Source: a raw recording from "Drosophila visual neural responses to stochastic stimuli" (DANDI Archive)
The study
The authors alter ion channel expression in single cell types of the fly motion-detection circuit and ask how the timing of these inputs sets the speed tuning of motion detection. T4 (light edges) and T5 (dark edges) are direction-selective; the amacrine cell CT1 is one of the inhibitory inputs to T4.

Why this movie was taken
It is one recording of many, made to compare T4/T5 responses between manipulated and control flies. This female has RNAi against the calcium channel cacophony in CT1. T4 and T5 in the optic lobe of the living fly express GCaMP6f (brighter when calcium rises), imaged by two-photon at 930 nm. Left: fluorescence, fixed contrast. Right: dF/F against each pixel's 25th percentile, -45.8% (black) to +560.6% (white). The clip is the first 780 of 12762 raw frames, 4 averaged per frame: 195 frames, 0-59.69 s, assuming 13 Hz (the series header says 3 Hz). The session included random gratings, but what was shown during this clip is not stored. Frames appear already motion-corrected; black margins and jumps can remain, and 14 raw frames were shifted back. Stripes or uniform flicker are probably stray stimulus light. Scale unknown; orientation may be rotated or mirrored. It may be uneventful.

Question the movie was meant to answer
Where and when, if at all, does T4/T5 calcium change during the session in a fly with this CT1 manipulation?

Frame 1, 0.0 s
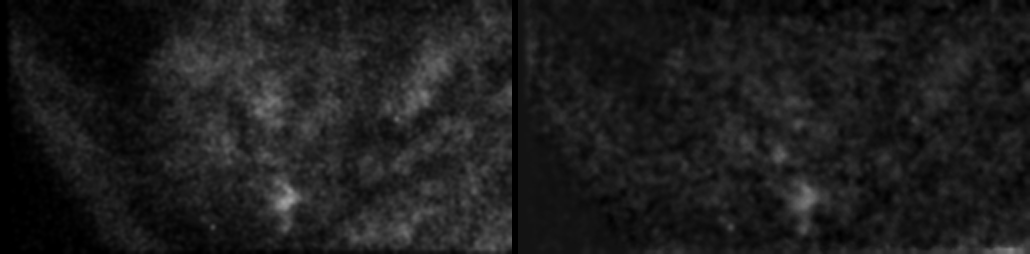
T4 and T5 neurons turn local light changes into direction signals: T4 dendrites in the medulla handle light edges, T5 dendrites in the lobula handle dark edges, and both send axons to four lobula plate layers, each tuned to one direction. Each dendrite compares inputs from neighbouring columns that differ in sign and timing. From other work, CT1 is a GABAergic amacrine cell whose terminals act almost independently in each column, inhibiting on the side that helps veto null-direction motion. Knocking down cacophony, the main presynaptic calcium channel, should weaken CT1's GABA release, so the experiment asks whether T4/T5 speed tuning shifts. GCaMP6f reports calcium in T4/T5, not CT1's output itself.

At this moment most of the population sits near its own baseline: the broad central neuropil and the oblique bands beside it fluoresce, but their dF/F is low and grainy. Those bands may be separate neuropil layers, though I cannot assign them. One compact patch low in the central neuropil stands out in both fluorescence and dF/F, so its processes carry raised calcium, perhaps from a local visual input or spontaneous activity. A fainter spot lies just above it. With the stimulus unknown, one frame cannot show whether calcium there is rising or falling.

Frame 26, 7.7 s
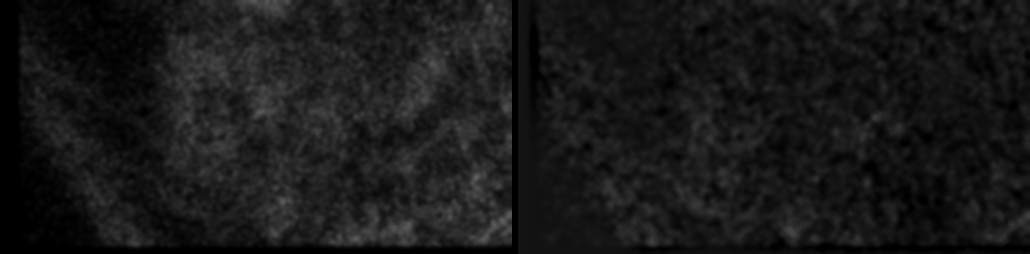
The T4/T5 processes that began with raised calcium return to baseline and the population then stays quiet. The compact patch low in the central neuropil, and the fainter spot above it, are gone from dF/F by 1.2 s and do not clearly recur through 7.7 s. That loss is fast enough for GCaMP6f, whose signal decays within a fraction of a second to about a second once calcium entry stops, so a brief local response that was already ending is plausible. A shift in tissue depth could also have removed it, since the recording moves slightly over this interval.

A spot near the lower edge fluoresces at 1.2-3.7 s, but its dF/F barely rises, so it may be largely resting fluorescence. The slight dimming of the oblique band by 7.7 s could equally be lower calcium or a focus change. Without the stimulus record, this quiet could mean no effective motion input was present, so it says nothing yet about the effect of weakening CT1.

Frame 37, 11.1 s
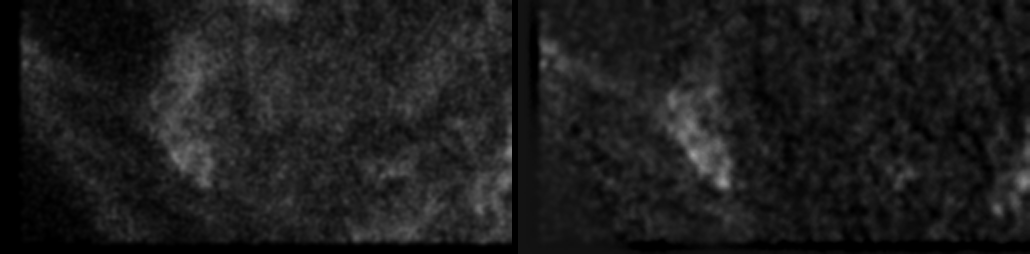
T4/T5 processes now become active in a sequence of separate patches, ending the quiet period. By 8.3 s calcium has risen in a cluster at the neuropil margin farthest from the long oblique band. By 9.2 s a short, compact patch nearby joins it, and at 9.8 s both are strong while part of a neighbouring band also brightens. That band is back near baseline by 10.5 s and the compact patch has faded, while the marginal cluster outlasts them. At 11.1 s, an elongated strip on the opposite border of the central neuropil lights up, together with the upper end of the oblique band and a thin strand joining the two.

The strip, strand and band end probably share active cells: T4 neurites run in bundles between their dendrites in the medulla and their terminals in the lobula plate (PMC6797552), so one retinotopic position could light all three. Naming the neuropils this way is an inference from layout. The fixed tissue shifts by only about 1% of the field width, far less than the strip's size, so calcium rather than displacement explains the new signal. Changing motion direction or position could recruit the earlier patches in turn; that is a guess without the stimulus record. CT1's effect cannot be judged without control flies.

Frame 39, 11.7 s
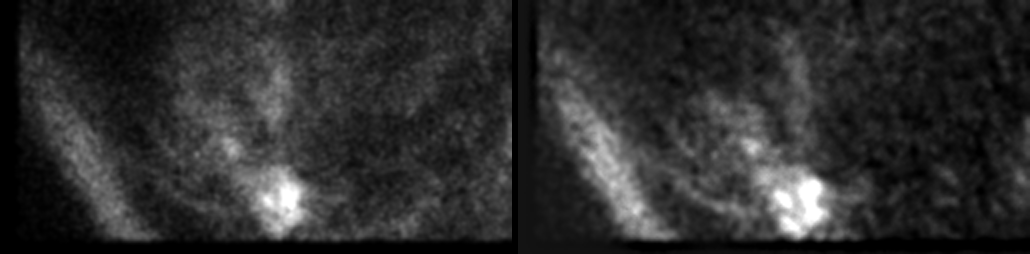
T4/T5 activity now crosses the central neuropil from the border strip toward the far margin. At 11.4 s calcium is raised through a mesh of fine processes beside the strip and in a short bright streak nearer the lower edge. By 11.7 s the strongest signal is a cluster of intense lobes, with dF/F at the display ceiling, on the side away from the strip. In 0.6 s the most active zone has moved by about a fifth of the field width. The oblique band follows the same timing: its upper and middle parts rise first, and by 11.7 s its middle and lower parts are strongest, near 300% dF/F, while the marginal cluster fades.

An edge or bar moving across the retinotopic map would recruit neighbouring neurons in this order. The parallel advance along the band suggests dendrites and axon terminals of the same cells in two neuropils, since axons from medulla to lobula plate keep their order through the chiasm (PMC6797552). The stimulus itself is unrecorded, so the cause is inferred. The tissue shifts by about 1% of the field width here, too little to mimic the advance. The cluster lies at the patch active at the start, so that site is probably responding again.

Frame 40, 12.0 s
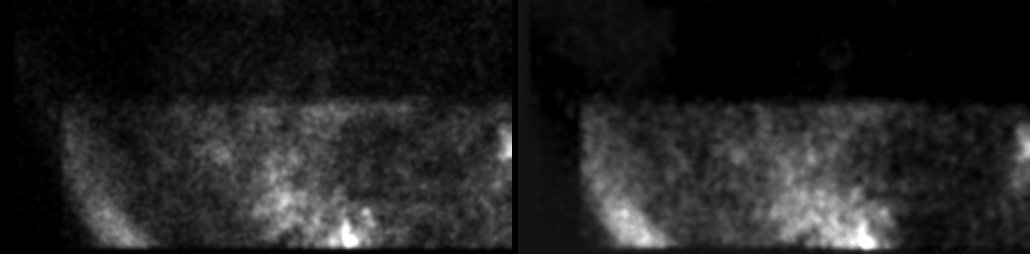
The wave of T4/T5 activity continues toward the far margin at 12.0 s. The intense cluster of 11.7 s gives way to a diffuse mesh and a bright spot at the lower edge, both farther from the oblique band, and the far margin also brightens. Along the band, the signal is now strongest at the lower end, near 285% dF/F, so its activity has also moved on. Successive retinotopic positions responding to a moving edge or bar would explain both advances, and the cluster's fall would then be calcium clearing behind the wave; a moderate drop in 0.3 s is possible for GCaMP6f.

The upper part of the tissue and the band's upper end are partly lost along straight margins, so activity there cannot be judged, and the band's curved outline is probably a product of that lost coverage. The optic lobe itself does not jump: fine fixed structures that remain visible lie within about 1% of the field width of their usual place. The dropped margins therefore come from how motion correction shifted these frames, not from a large movement of the brain in the displayed tissue.

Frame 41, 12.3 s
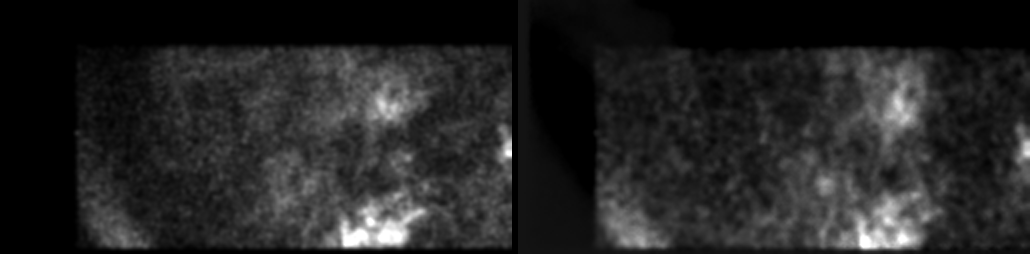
T4/T5 activity moves another step toward the far margin by 12.3 s. The spot at the lower edge broadens into a cluster of intense lobes, and a second patch appears above it at about the same distance from the oblique band, so the active zone is now a row of patches standing across the direction of travel. Behind it the diffuse mesh thins. At the band's lower end, inside the usable field, dF/F falls from about 285% to 156%. The patch at the neuropil's far margin remains bright.

Activity rising ahead and falling behind is what a moving edge or bar would produce in a retinotopic array, although the stimulus is unrecorded. Separate patches within the row could be groups of columns or different direction layers, which is a guess. The second patch's upper part lay outside the usable field at 12.0 s, but its lower part was inside and dim, so new calcium entry is likely. The tissue is within about 1% of the field width of its usual position, so displacement does not explain the advance, and opposite changes ahead and behind argue against uniform stray light.

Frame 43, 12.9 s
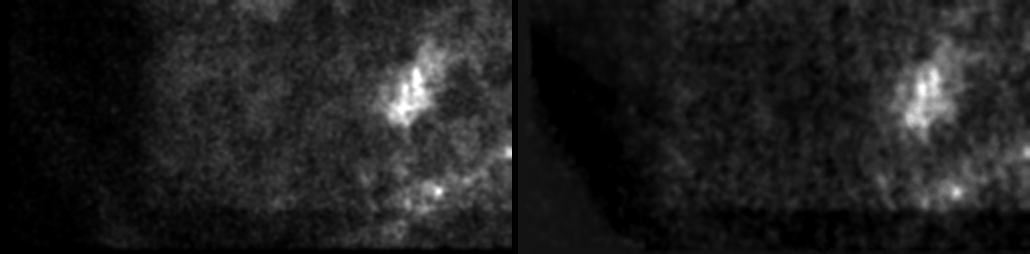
The leading T4/T5 group, above the lower cluster, now carries the strongest calcium signal as the wave nears the far side of the central neuropil. The patch that appeared at 12.3 s grows and brightens by 12.6 s, then stays intense at 12.9 s as a narrower set of bright lobes slightly farther from the oblique band. The neuropil on the band-facing side, where the wave began, is quiet again, and the band's lower end falls to near baseline by 12.6 s while still inside the usable field, so the band has finished responding.

The lower cluster breaks into lobes and then shrinks to one spot on a thin oblique strip. Some of its area falls in a margin partly lost at 12.9 s, but other lobes fade inside the usable field, so calcium there is clearing. The tissue stays within about 1% of the field width of its usual place, which leaves little room for displacement.

A stimulus crossing the retinotopic map would end in this way, with recruitment at the leading side and decay behind, but nothing here is specific to CT1.

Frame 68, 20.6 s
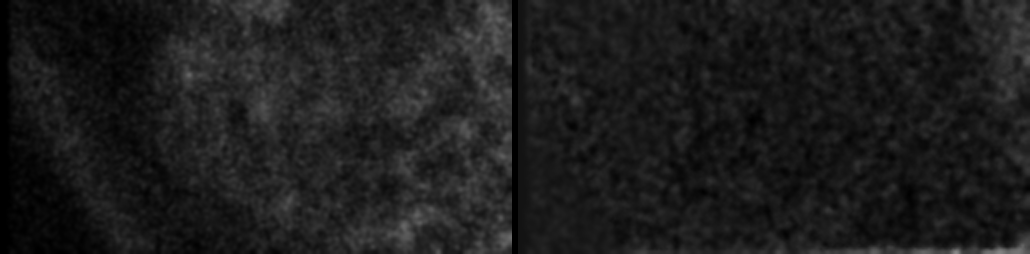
The wave of T4/T5 activity finishes at the far margin, and the population then returns to near baseline. At 13.2 s the intense patch has roughly halved while a chain toward the margin is active; by 13.5-14.2 s only faint dF/F at the margin remains. A fall by half within a few tenths of a second fits GCaMP6f clearance, and the tissue holds its place, so this is decay rather than displacement. From 11.1 s at the border strip to the margin, the crossing took about 2.5 s. The oblique band can be seen again once its lost margin returns, and it is near baseline; its apparent drop below baseline at 12.9 s was missing coverage.

Small, weak signals follow. Processes near the lower edge brighten modestly around 15.4-18.2 s and fade by 20.6 s; at 18.2 s other neuropil patches rise faintly too, and at 19.4 s a spot appears at the far margin. Weak input, spontaneous activity or slight focus drift could explain these. The bright line along the lowest border at 19.4-20.6 s is probably a motion-correction edge, not calcium.

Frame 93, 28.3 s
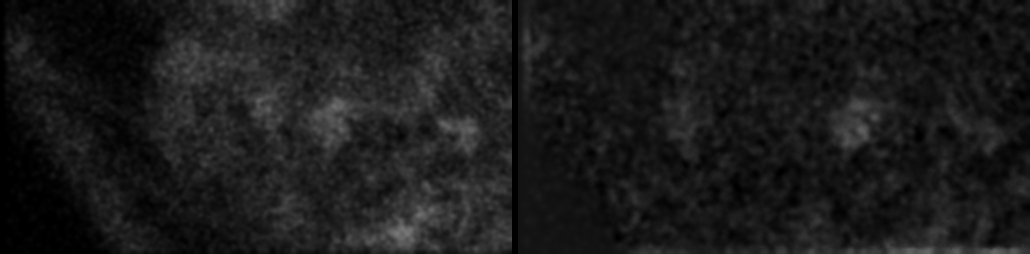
T4/T5 activity again crosses the central neuropil from the border facing the oblique band to the far margin, with very little tissue movement. By 21.8 s calcium has already risen along the far margin and in a chain beside it. At 22.8-23.1 s a thin curved strip lights the opposite border; at 23.4 s the tissue just inside it is active, at 23.7-24.0 s the middle of the neuropil, at 24.6 s an intense cluster near the lower edge, and at 24.9 s the chain toward the far margin. Most of this decays by 25.8 s and is near baseline by 27.1 s; at 28.3 s a moderate patch remains within the central neuropil.

This repeats the direction of the crossing at 11.1-13.2 s about 12 s later, so a second stimulus moving the same way across the retinotopic map is likely. The oblique band, however, rises by only about 20-50% dF/F, against roughly 300% before. If the band is the T4 dendrite layer of the medulla, a dark edge driving mainly T5 would give such a result, because T4 prefers light edges and T5 dark ones (PMC5582866). Both the neuropil's identity and the edge's contrast are inferences, and CT1's contribution cannot be isolated.

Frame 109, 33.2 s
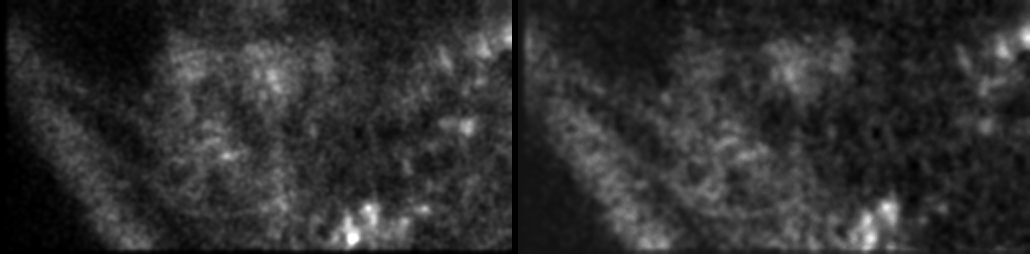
Some T4/T5 processes now hold raised calcium for seconds, while others respond briefly, before activity broadens across several neuropil regions. The moderate central patch persists to 29.2 s, a small spot beside it peaks at 29.8 s, and both are near baseline by 30.8 s. The lower-edge cluster appears at 29.2 s, is intense by 30.8-31.7 s, dips at 32.3 s and is still bright at 33.2 s. Its two main lobes keep their places, and four seconds outlasts a single GCaMP6f transient, so calcium entry there is probably sustained or repeated.

The oblique band rises in its lower part from 29.8 s, fluctuates, then brightens along most of its length at 33.2 s, together with the central mesh, an upper patch and far-margin spots. Quiet tissue between them argues against uniform stray light, and the band's stable position against a large jump, though focus may contribute. A wider or more effective stimulus could recruit several layers or neuropils together, but that is a guess.

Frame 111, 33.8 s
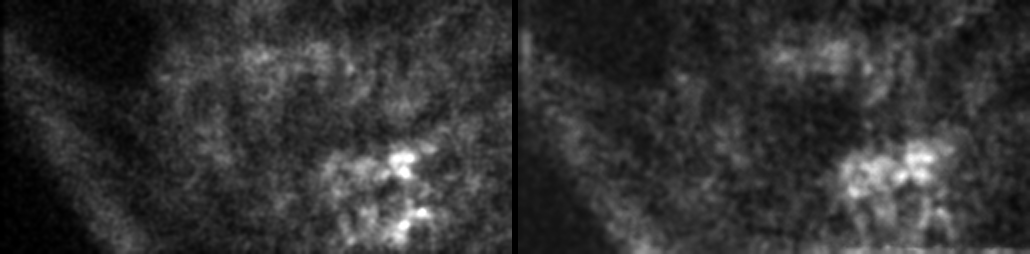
T4/T5 activity begins to cross the central neuropil from the far-margin side toward the oblique band. At 33.5 s an intense oblique strip appears above the lower-edge cluster, in tissue that was near baseline at 33.2 s, while the far-margin spots fade. By 33.8 s a broad group of bright lobes reaches from the strip's site toward the central neuropil. Rapid calcium entry into neighbouring processes explains this best, because fine fixed structures keep their places to within 1% of the field width.

The oblique band behaves differently. It had risen along its whole length at once by 33.2-33.5 s, and at 33.8 s it dims along its whole length, so that response was not a travelling one. A sudden wide-field change could cause such a simultaneous rise, which is a guess. The lower-edge lobes brighten with the new group, and their dF/F more than doubles from 33.2 to 33.8 s, so calcium as well as resting fluorescence contributes there.

As at 12.3-12.9 s, activity appears above the lower cluster, but now it is heading the other way. A stimulus moving in the opposite direction over the retinotopic map would explain that.

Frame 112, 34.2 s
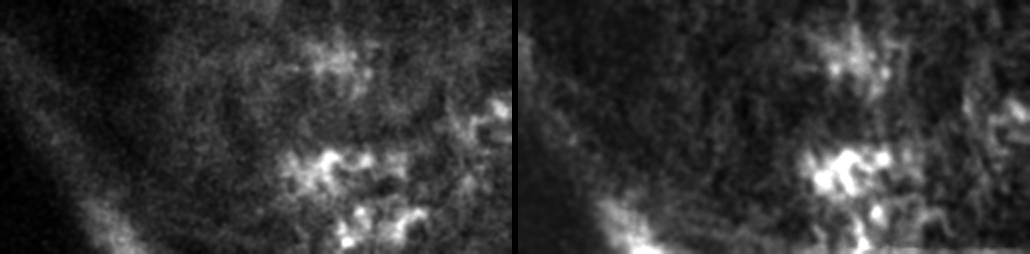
T4/T5 activity moves another step toward the oblique band, and the band now begins a second, travelling response. Above the lower-edge cluster, the lobes farther from the band, strongest at 33.8 s, dim while those on the band-facing side become intense, with dF/F near the display ceiling. The lower-edge lobes still fluoresce, and two small ones show high dF/F. The lower end of the oblique band brightens sharply to about 200% dF/F while its middle and upper parts stay near 50%. The upper patch becomes more compact and a chain at the far margin reappears.

Rising activity on the leading side and falling activity behind it fit a moving edge or bar recruiting successive retinotopic positions, with the band's lower end answering at the same time as the matching part of the central neuropil. The tissue shifts by only about 1.4% of the field width, less than the advance, and its fine structure is still recognisable, so displacement and depth change are minor. The first lobes dim quickly, but a fall by about half in 0.3 s is within reach of GCaMP6f. The stimulus is unrecorded, so its motion is inferred.

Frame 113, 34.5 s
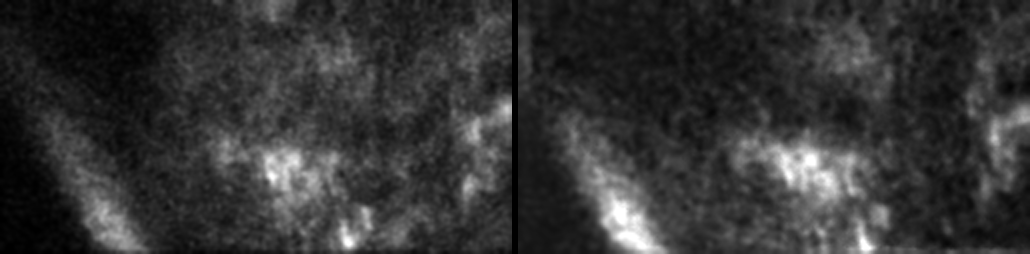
T4/T5 calcium now rises along the lower half of the oblique band while the active group in the central neuropil moves closer to it. At the band's lower end dF/F reaches about 370%, its middle part climbs from 50% to about 180%, and its upper part remains low, so activity is advancing upward along it. In the neuropil the intense group above the lower-edge cluster weakens on the far side and shifts toward the band, the upper patch fades, and most lower-edge lobes dim, leaving one bright. The far-margin chain strengthens separately.

This is another step in the same direction since 33.5 s, and the band and neuropil advance together, as expected if dendrites and terminals of the same cells respond to a stimulus sweeping across the retinotopic map. Such opposite changes argue against stray stimulus light. The group looks softer than before, as would happen if different processes have been recruited, and some blur may add to this. Fixed structures stay within 1% of the field width of their places and keep their match to quiet frames, so local distortion or depth change is unlikely to explain the advance.

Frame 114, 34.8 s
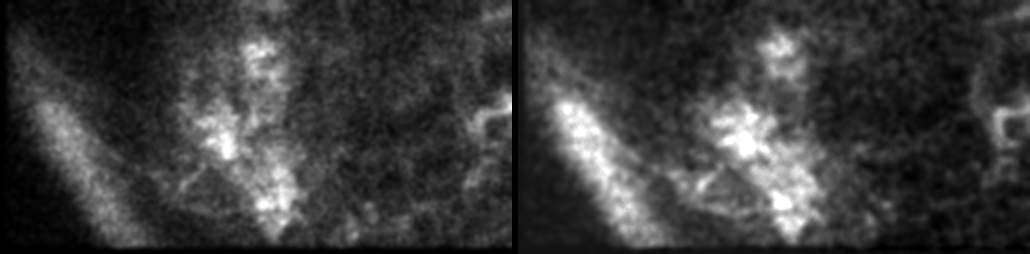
The T4/T5 wave advances in the band and the central neuropil together. Along the band, calcium now peaks in the middle and upper half, at about 470% dF/F, the upper end has risen from about 50% to 275%, and the band's outline stays nearly in place. Activity advancing along the band is therefore well supported.

In the central neuropil, an intense lobed patch sits nearer the band, a second extends toward the lower edge, and a brighter upper patch also lies closer to the band. Together they form an oblique line of activity facing the band, while the tissue the wave has left, toward the far margin, is near baseline apart from a few marginal processes. The fixed tissue is offset by less than 1% of the field width, so neither a rigid shift nor a local distortion is needed; the line is most simply the current retinotopic position of a moving stimulus. Fine processes newly outline a dim space between band and neuropil. They could be neurites linking the two, filled with calcium as their cells respond, though which neurons they belong to is a guess.

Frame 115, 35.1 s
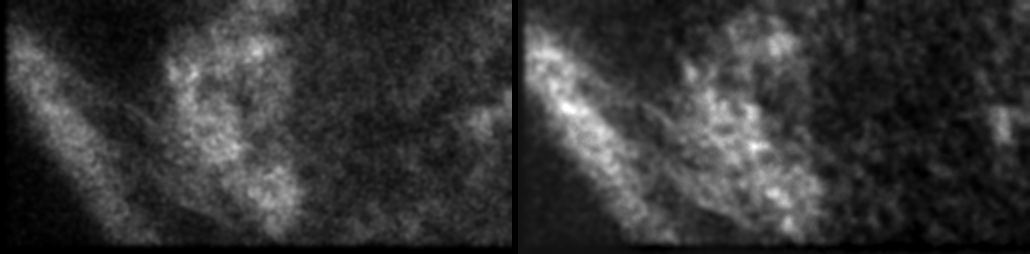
The T4/T5 wave reaches the band-facing side of the central neuropil as the oblique band's activity reaches its upper end. Along the band, dF/F rises to about 380% at the upper end and falls to about 190% toward the lower end. This is a further step in the same direction and supports the reading that neighbouring processes are recruited in turn by input crossing the retinotopic array.

In the neuropil, the intense middle patch drops to a moderate mesh and the lower and upper sites weaken. The newest activity is on the band-facing side, between the middle and upper sites, so the wave is still moving even though the older sites hold their places while they decay. Calcium left behind by the passing input would give this broad, even appearance. The far-margin chain shrinks to a spot. Fine lines remain visible in the gap between the band and neuropil, as if neurites there still carry calcium.

The tissue is offset by about 1.6% of the field width in this frame and the texture is softer, so some blur from motion is likely, but it is too small to produce the change along the band.

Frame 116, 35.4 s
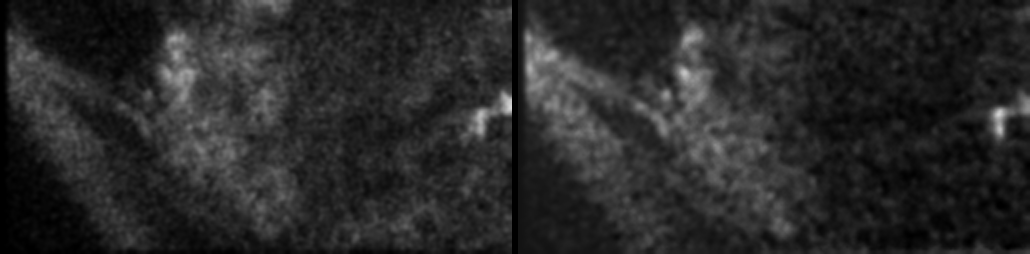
T4/T5 calcium now clears behind the finished crossing, with the last activity at the neuropil border facing the oblique band. Lobes on the upper, band-facing side become compact and distinct, a thin strand with raised dF/F runs from the band's upper end to that border, and a dim gap separates it from the band. The same three elements, band end, strand and border, were active together at 11.1 s, at the opposite end of a crossing. The strand is therefore probably a bundle of active neurites joining two neuropils; T4 neurites run in such bundles through the inner chiasm (PMC6797552). Its identity remains an inference.

The band dims by about half along its length, and the middle and lower central sites fade to a weak mesh. That pace fits GCaMP6f clearance after input has passed. Fine fixed structures match those of the quiet frames as well as before, so a change of depth is not needed to explain the strand or the fall. The far-margin spot intensifies almost in place, which suggests separate local calcium entry there.

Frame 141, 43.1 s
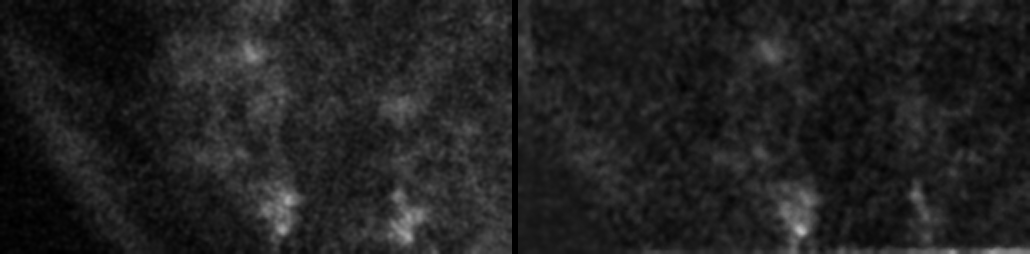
T4/T5 activity moves from the far margin into processes nearer the lower edge, then largely subsides. By 36.6 s the thin strand has faded along with the band and the central neuropil is quiet, as expected if the strand's signal was calcium in active neurites. The far-margin processes, however, are intense and more extensive. By 37.8 s they are weakening while the chain leading inward from them gains calcium. By 39.4 s that activity lies mostly in the chain's lower part, and a separate lower-edge cluster on the side facing the oblique band has appeared.

That cluster stays bright in place to 43.1 s, longer than one brief GCaMP6f transient, so its calcium entry is probably sustained or repeated. The oblique band rises only modestly around 40.6-41.8 s. By 43.1 s the chain's dF/F has shrunk to a short streak although its lower lobes still fluoresce, so resting fluorescence contributes there.

Unlike the crossings at 11.1-13.2, 23.1-24.9 and 33.5-35.4 s, these sites hold their positions for seconds. A stationary, flickering or slowly changing local input could keep them active, but that is a guess.

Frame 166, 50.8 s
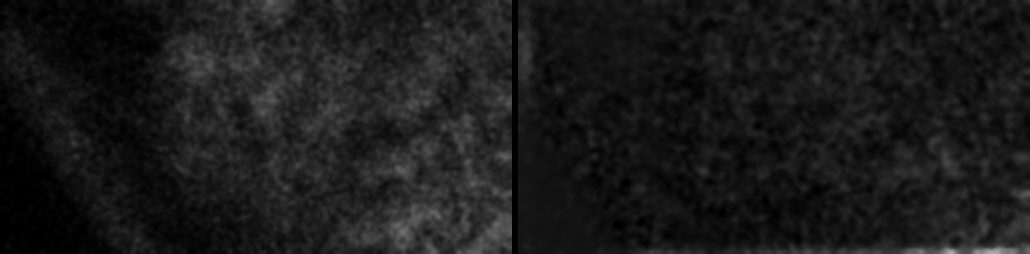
T4/T5 activity crosses the central neuropil from the far margin toward the oblique band, before the population returns to near baseline. The sustained lower-edge cluster weakens by 44.3 s and is gone by 45.5 s, when a compact patch and thin branched processes at the far margin become intense. At 45.8-46.2 s the active zone has moved inward, at 46.5-46.8 s it lies in the middle of the neuropil, and at 47.1-47.4 s it reaches the side facing the band, where it fades. This is the same direction as at 33.5-35.4 s, about 12 s later, so a second stimulus moving that way is likely.

The oblique band, however, stays at its quiet level throughout, whereas it reached several hundred percent dF/F in the earlier crossing. Central activity without the band fits a stimulus that drives terminals of one class only. If the band holds T4 dendrites, this would be mainly T5 responding to a dark edge, since the lobula plate receives both; that assignment is a guess.

A far-margin spot stays bright to 48.6 s, and the lower-edge lobes give a real transient then, reaching about 160% dF/F before fading by 50.2 s. By 50.8 s dF/F is low almost everywhere.

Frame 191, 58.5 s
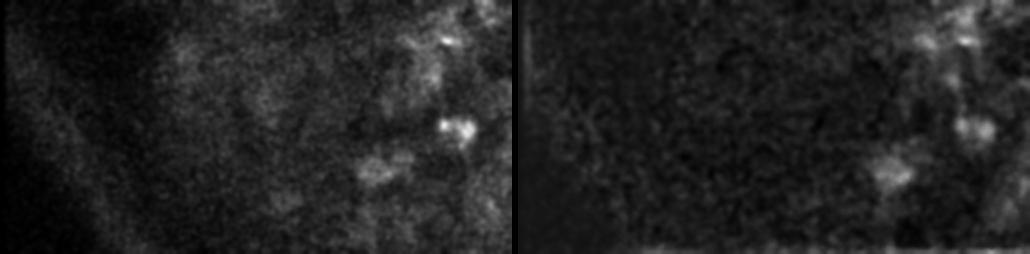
After several more seconds of near-rest, T4/T5 calcium rises in many places at once, then becomes confined to processes toward the far margin. Through 56.0 s the population stays close to baseline apart from weak signals at 52.0-53.2 s in the band's upper end and the central neuropil, and brief ones at lower sites at 53.5-55.4 s. By 57.2 s calcium is raised along the whole oblique band, in central patches, at the far margin and in the lower-edge cluster. The band rises by about 100% dF/F from end to end together, unlike its travelling response at 34.2-35.1 s, so a wide-field change in the stimulus is a reasonable guess.

By 58.5 s the band, central patches and lower-edge lobes have faded, which 1.3 s allows for GCaMP6f. The top marginal spot and a lobed group below it persist in place, more marginal processes join, and a new patch appears above the former lower cluster. Those fixed sites argue against a large rigid shift. A broad input narrowing to fewer retinotopic sites or layers would fit, but that is a guess.

The strand beside the band is also faintly visible at 57.2 s while the band is active, which supports neurites that fill with calcium when their cells respond.

